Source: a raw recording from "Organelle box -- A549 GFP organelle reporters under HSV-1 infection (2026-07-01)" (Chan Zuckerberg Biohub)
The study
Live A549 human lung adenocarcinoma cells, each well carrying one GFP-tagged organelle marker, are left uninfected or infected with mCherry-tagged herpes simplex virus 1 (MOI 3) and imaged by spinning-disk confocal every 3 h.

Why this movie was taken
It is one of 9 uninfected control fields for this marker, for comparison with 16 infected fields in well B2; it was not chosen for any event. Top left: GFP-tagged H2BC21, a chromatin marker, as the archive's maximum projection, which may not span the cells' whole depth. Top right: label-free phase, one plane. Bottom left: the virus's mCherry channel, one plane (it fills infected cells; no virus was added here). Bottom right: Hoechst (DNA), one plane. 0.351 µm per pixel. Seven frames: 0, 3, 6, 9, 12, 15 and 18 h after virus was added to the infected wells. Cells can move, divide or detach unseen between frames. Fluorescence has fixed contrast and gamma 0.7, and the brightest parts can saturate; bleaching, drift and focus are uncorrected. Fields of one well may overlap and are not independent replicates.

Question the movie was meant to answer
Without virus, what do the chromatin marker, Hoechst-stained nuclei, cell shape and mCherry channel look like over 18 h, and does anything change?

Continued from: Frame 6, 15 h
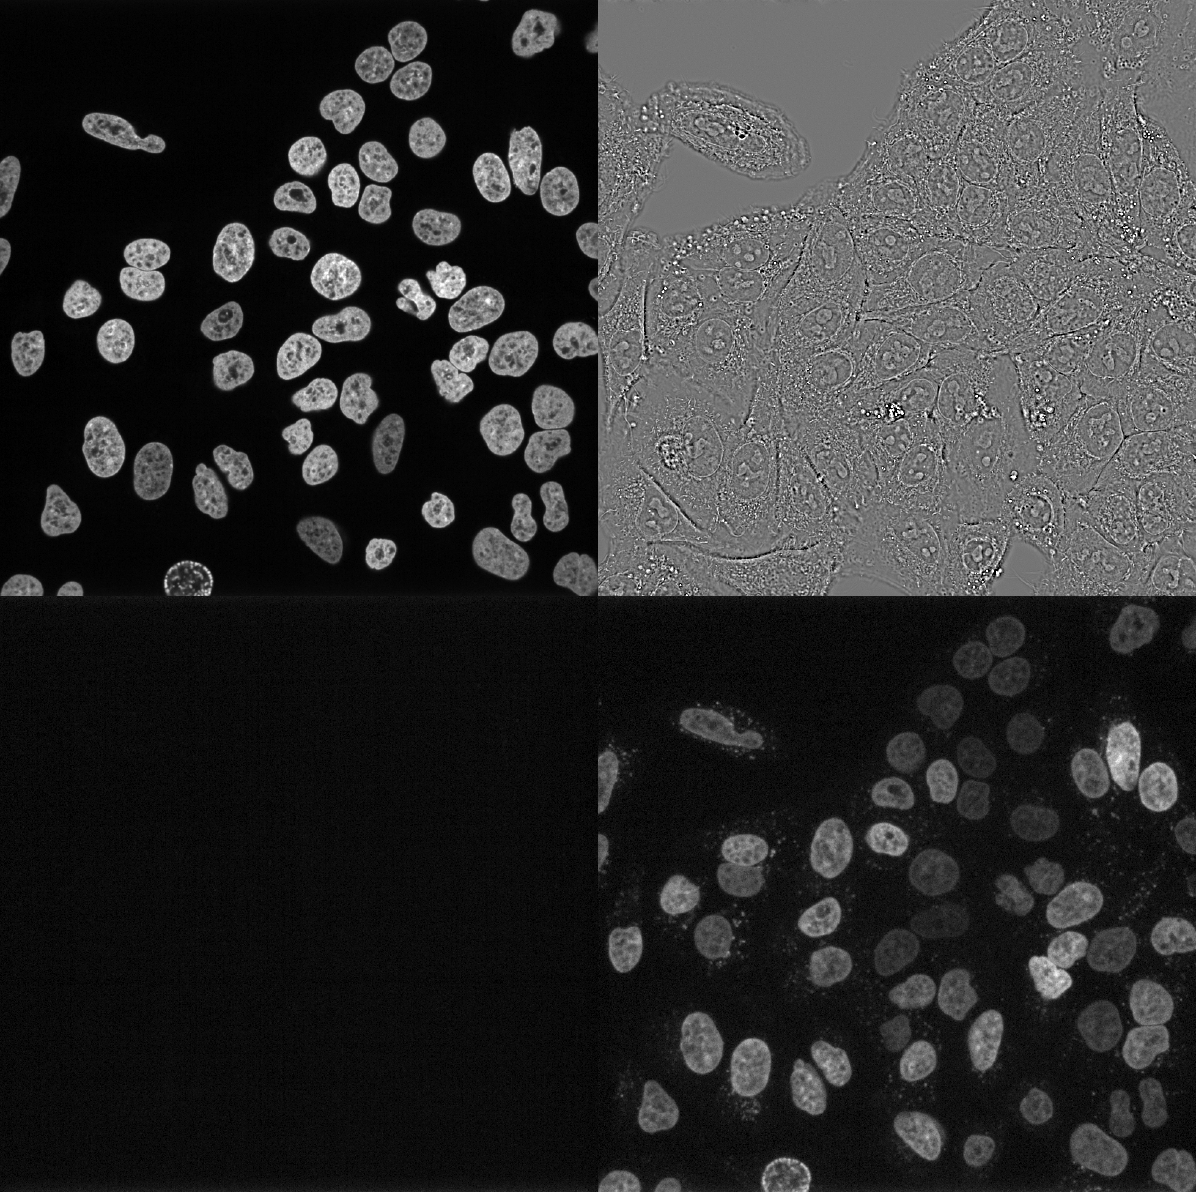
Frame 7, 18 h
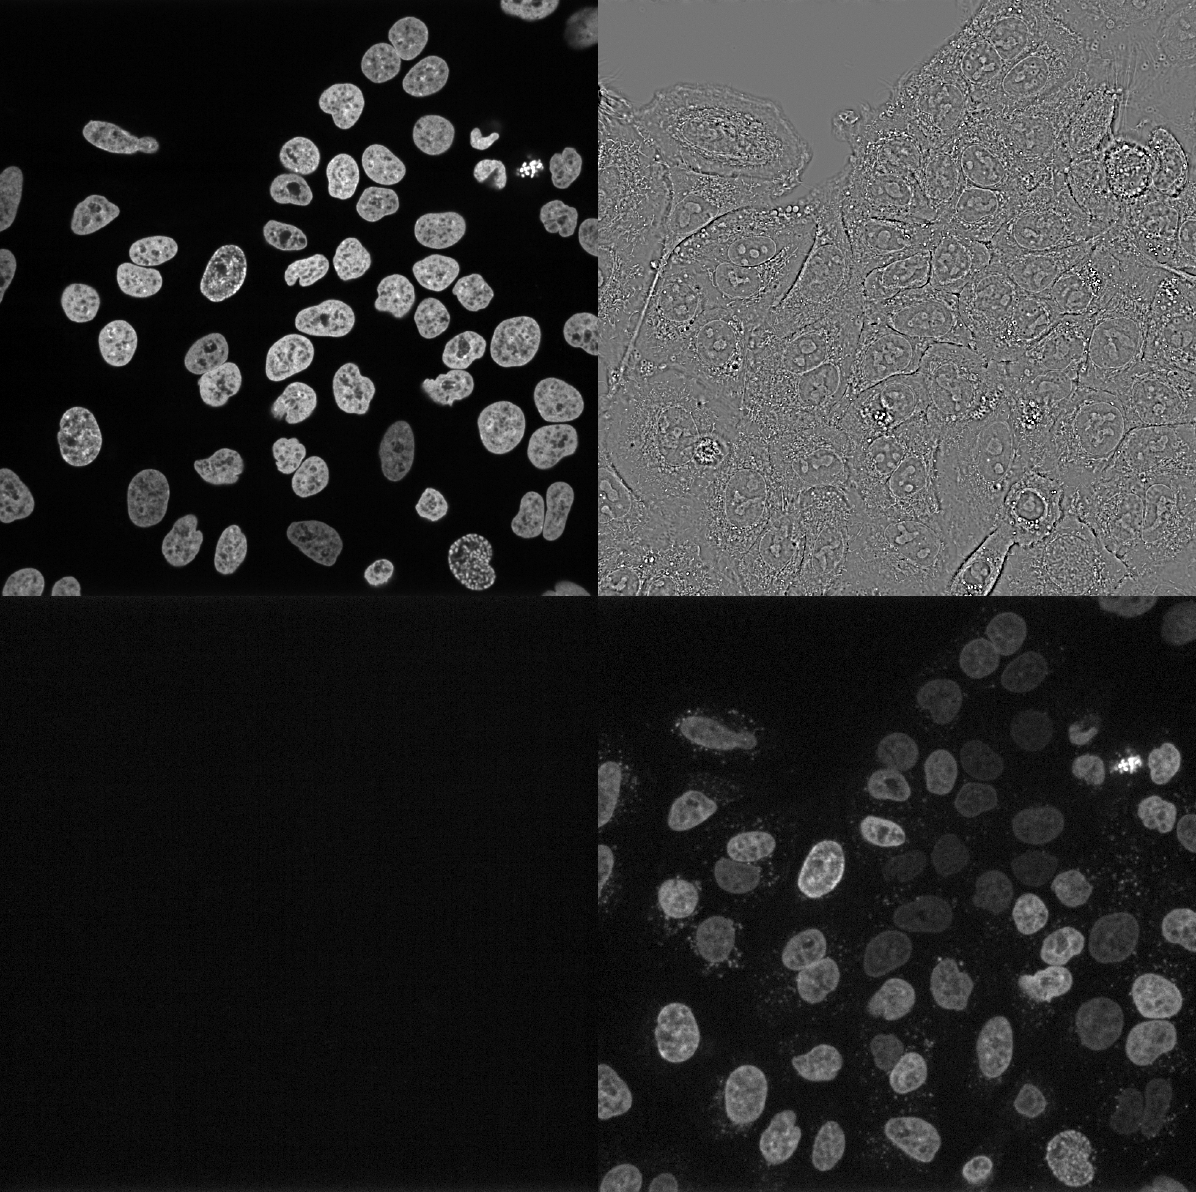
The sheet is still proliferating at 18 h, with no sign of crowding arrest. Three neighbours on one flank are in or through mitosis: the large Hoechst-bright nucleus is now a dense chromosome cluster in a rounded cell, probably prometaphase, while the nuclei on either side have probably each yielded a smaller pair, one crescent-shaped and notched. Two central nuclei have likewise given way to smaller pairs. The dim mother's daughters are dim in Hoechst, dimmer than she was, and the brighter mother's are brighter, though these sisters differ from each other.

Two more nuclei now carry condensed chromatin dots at the rim and inside, in both H2B and Hoechst, and their cells remain spread. That favors prophase over apoptosis, although the first such nucleus cannot be traced. Rim dots alone are therefore not evidence of infection.

The deeply lobed and dumbbell pairs have filled out, supporting early-G1 re-expansion. A spread cell now fills the gap beside the formerly isolated cell, whose nuclear bud persists. With mCherry still dark, the chromatin changes across these 18 h are mostly explained by the cell cycle.

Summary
Uninfected A549 cells cycle asynchronously in an adhesive sheet. At mitosis, they round up and condense their H2B-bearing chromatin. The daughters then flatten, and their chromatin decondenses as the nuclei refill.

At 0 h most nuclei were mottled and in interphase; one compact DNA mass was probably late in mitosis. By 3 h three cells held condensed chromosomes, and two divisions had probably run unseen at the sheet's tip. Probable daughter pairs replaced the 3 h figures by 6 h. New metaphases at 6 h had given way to daughters by 9 h, when a plate, a chromosome cluster and two parallel DNA bars marked three further mitotic cells. By 12 h those figures were gone, and earlier daughters had enlarged. More daughter pairs appeared at 15 h. At 18 h one cell was probably in prometaphase, and two spread cells had chromatin dots consistent with prophase.

Visible nuclei rose from about 37 to about 67 across 18 h. Division probably accounts for much of that rise, although cells also crossed the field's edges. Spreading and probably migration closed much of the open ground.

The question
The movie answers clearly at population level and partly for individual cells. Without virus, mCherry stays dark and flat in every frame; in an infected field examined for comparison, it fills cells from 6 to 9 h. H2B and Hoechst show mottled interphase nuclei with nucleolar gaps, varied and often lobed shapes, and no general collapse of chromatin to the rim: the median rim-to-centre H2B ratio stays near 1.0 to 1.15, against about 2 at 18 h in the infected field. What changes is cell-cycle state (mitosis is clearest at 3, 6, 9 and 18 h), nuclear number and sheet coverage (0 versus 18 h). Median nuclear Hoechst falls by about half, as it does in a second control field. It also falls in a nucleus that shows no sign of dividing, so dilution by division is not the whole cause; dye loss, bleaching or focus could contribute.

Chromatin dots at the rim at 15 and 18 h show that this feature alone does not indicate infection. Three-hour gaps leave lineages, and the 15 h nucleus's fate, unresolved.

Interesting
A possible recovery: the fragmented, Hoechst-bright nucleus at 0 h was probably followed by a budded one at 3 h, a compact one at 6 and 9 h, a mottled one at 15 h and chromosomes at 18 h. A damaged or missegregated nucleus may have recovered and entered mitosis, or debris may have overlain a healthy cell. Confidence is low to moderate; imaging every few minutes with a caspase reporter would separate these.

A stable nuclear bud: the initially isolated cell keeps its bud from 0 to 18 h without visibly dividing. It could reflect a chromatin bridge, weak lamina or missegregated chromosomes. Persistence is nearly certain, its cause unknown; lamin and centromere staining plus DNA-damage markers would test this.

Hoechst differences unlike H2B: neighbours differ strongly in Hoechst. Probable sisters often resemble each other but are often dimmer than their mother. Heritable dye efflux, perhaps through ABCG2, which is enriched in a Hoechst-excluding minority of A549 cells (PMC6000669), or DNA content could contribute. Confidence is high for the difference, low for the cause; efflux inhibition and fixed-cell DNA measurement would distinguish them.

